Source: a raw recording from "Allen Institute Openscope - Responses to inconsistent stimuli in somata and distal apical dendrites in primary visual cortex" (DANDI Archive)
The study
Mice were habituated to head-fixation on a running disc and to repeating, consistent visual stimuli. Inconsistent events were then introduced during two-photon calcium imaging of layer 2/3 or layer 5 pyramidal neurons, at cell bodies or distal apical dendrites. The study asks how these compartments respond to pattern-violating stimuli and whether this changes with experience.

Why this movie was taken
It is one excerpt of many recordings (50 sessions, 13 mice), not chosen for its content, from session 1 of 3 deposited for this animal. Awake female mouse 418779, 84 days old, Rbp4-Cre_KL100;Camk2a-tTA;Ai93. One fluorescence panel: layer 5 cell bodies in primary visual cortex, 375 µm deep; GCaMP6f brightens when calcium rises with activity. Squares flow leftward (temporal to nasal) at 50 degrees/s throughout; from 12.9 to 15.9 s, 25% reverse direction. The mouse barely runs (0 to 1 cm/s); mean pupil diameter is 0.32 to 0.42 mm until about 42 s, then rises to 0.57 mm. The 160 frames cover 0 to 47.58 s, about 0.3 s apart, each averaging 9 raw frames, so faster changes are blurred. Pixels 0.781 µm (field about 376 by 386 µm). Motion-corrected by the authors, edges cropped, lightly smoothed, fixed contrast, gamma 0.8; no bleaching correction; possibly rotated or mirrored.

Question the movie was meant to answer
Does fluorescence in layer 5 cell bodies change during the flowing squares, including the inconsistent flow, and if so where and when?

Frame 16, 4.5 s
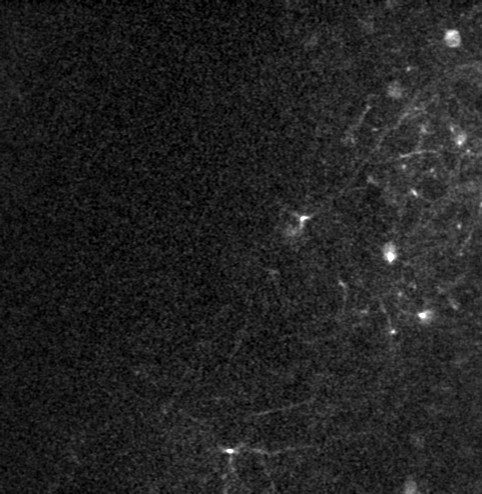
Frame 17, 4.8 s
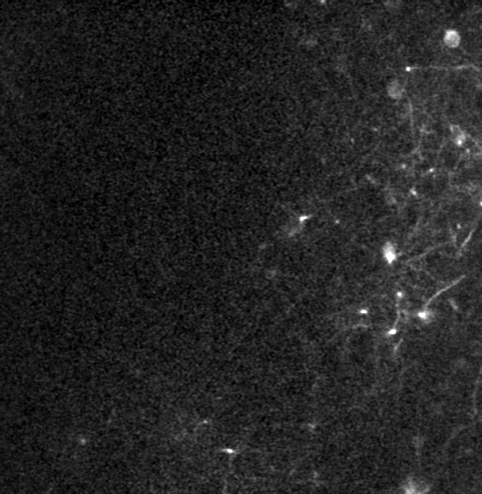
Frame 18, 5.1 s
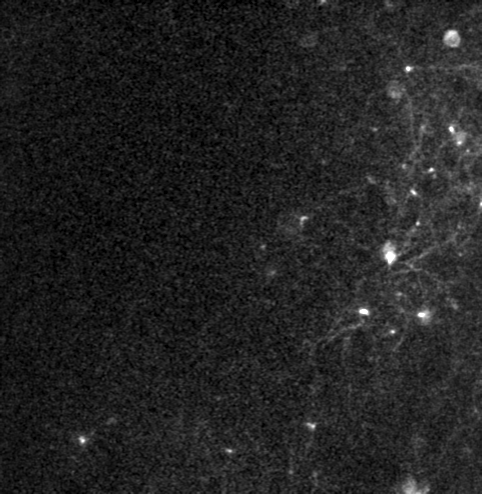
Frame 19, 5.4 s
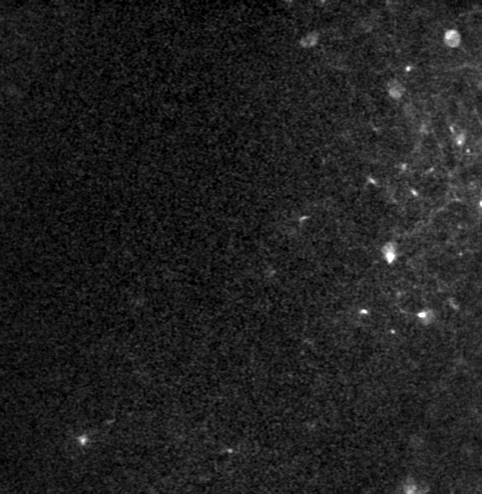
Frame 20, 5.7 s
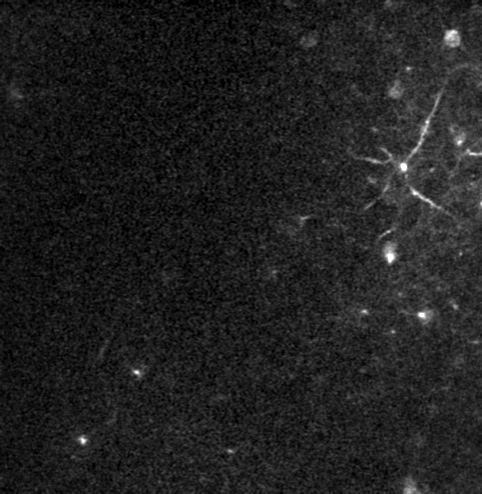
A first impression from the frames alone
Much the same set of neurites lights twice, about 33 s apart, in a similar order. Seen: at 4.5 s the darker-region arbor lights. At 4.8 s the linked puncta, the process reaching the burst cell's spot and a parallel edge segment light. The side punctum appears at 4.8 s and is strongest at 5.1 s. At 37.1 s the same darker-region arbor lights. At 37.7 s the same linked puncta, process and edge segment light, and the side punctum is again strongest one frame later, at 38.0 s. The notes treat these as separate co-activations and do not compare the order. Inference: a recurring ensemble or short activity sequence in layer 5 under unchanged flow could explain this. Some members may be branches of one neuron, and the rest of each episode differs (the trunk between the upper somata joins only the first), so two repeats could be chance.

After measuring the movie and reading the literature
Repeated neurite lighting is three neurons, likely coincidence
In a mouse visual cortex, a set of thin nerve-cell branches flashes twice about 33 seconds apart, but the pieces belong to about three nerve cells, their spacing in time differs between the two flashes, and in short clips from the next two days the first two cells were never active together, so the repeat is best read as coincidence, though a rare true sequence cannot be excluded.

The deciding test, the whole session at 30 Hz with a z-stack, cannot be run here. What follows rests on two episodes, and on surrogate tests that barely detect planted repeats (p 0.125 and 0.061).

The first reader saw correctly. In both episodes the darker arbor, the linked puncta with their process and edge segment, and the side punctum light far above noise at the stated frames, with stable landmarks. Hubs clip at their peaks, but unclipped branches give the same frames.

The listed set is fewer independent members than it appears. Puncta, process and edge segment follow one time course in 2 of 2 events here and 2 of 2 the next day, so they are very probably one neuron, B. One punctum also receives signal from the burst cell. The side punctum C has its own branches, and 8 of its 10 onsets lack A and B. Arbor A is about 160 µm away. This fits the widespread within-cell events reported for V1 layer 5 (PMC6974354). That hubs are cut trunks is inference.

Order A, B, C holds twice, with ties. Spacing does not: A leads B by about 0.13 s then 0.69 s, B leads C by about 0.23 s then 0.07 s. Unit E follows B in the first episode and precedes A in the second. Of 11 and 8 hubs starting in the two windows, 4 are shared (P 0.31); the first episode shares 5 with frames 64-68. Circular shifts favour repetition (p 0.002), but they erase the population burst at frames 16-18. Event swaps that keep it give p 0.15-0.82.

On later days A and B never pair: 2 B events without A in session 2, and 1 A event without B in session 3, although both resting hubs are visible. C follows B once in session 2, and precedes A by two frames in session 3. The A-B-C order repeats in 0 of 2 same-animal clips. Each is 48 s, so a rare or day-specific motif remains possible, as does a loose B-C link.

Processing: averaging nine raw frames cannot create the flashes but can blur or hide lags under 0.3 s; a single plane makes one neuron look like several pieces; a 48 s excerpt of a 70-minute session can make two coincidences look like a rule.

Cause is untested. Activity follows pupil increase here, not clearly in four other movies. The source passages read do not report this. The observation stands; the ensemble reading is not supported.

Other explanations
1. Recurring ordered A-B-C ensemble. For: 2 of 2 episodes here; circular shifts give 0.64 triples against 5 found (p 0.002). Against: that null removes population bursts; spacing not kept; E reverses place; A-B pairing 0 of 3 on later days though both resting hubs are visible. 7%.
2. All pieces one neuron. Against: A, about 160 µm away, and B each fire without the other on later days; C fires alone, with at most weak signal at B. 2%.
3. Looser B-C link (about 28 µm apart). For: 3 of 4 B events over sessions 1-2 have C within a frame or so. Against: C is the most active hub, 10 onsets, so chance pairing is likely; 1 B event has no C. 15%, untested.
4. Shared stimulus drive. The recorded reversal (12.9-15.9 s) lies in neither episode; square positions were not available. 10%, untested; could overlap with the main reading.
5. Motion, focus or processing artefact. Landmarks stable, events cell-specific and one to a few frames long. 1%.

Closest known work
Nearest: PMC6974354 (passages opened), V1 layer 5 neurons in awake mice: transients widespread and highly correlated through the tuft and highly coupled with trunk and soma. Same: branches of one cell light together. Differs: different depths and mainly GCaMP6s; no test of order between cells. What is left as new: only an untested day-1 coincidence of three neurons, twice.
PMC3689151 (passages opened): repeated multineuronal sequences in hippocampal CA3 slice cultures at 500 frames/s, against event-swap surrogates that keep network timing. Same: question and null. Differs: tissue and time scale; its excess falls with coarser bins, here 297 ms.
PMC8376248 (passages opened): layer 2/3 V1 ensembles, over half stable over days, with circular-shift surrogates. Differs: layer, many more cells, coactivity not order.
PMC5105162 (passages opened): rapid dilations accompany noradrenergic axon activity; bears only on the arousal idea.
PMC9925052 (abstract only): model of repeatable sequences, turtle cortex.

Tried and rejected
Motion or focus change. Process belonging to the earlier burst cell: follows B. Automatic clustering left 106 fragments that split single neurons, so 30 hand-chosen hubs were used; this choice may bias the tests. Circular shifts as sole null: they destroy population bursts. Pupil as a general explanation: this movie only. Wider search windows gave isolated hits: session 2 A z 5.6 at frame 112, away from B events, and session 3 B z 6.9 at frame 80, when the burst cell beside it was active; centred windows gave at most 4.5 and 4.2. An apparent lone process signal in session 2 at frame 84 is not at the fixed B pixels (z 3.7 and 0.2). The automatic session 3 match of the lower-left patch failed (ncc 0.22); A was confirmed there by its arbor.

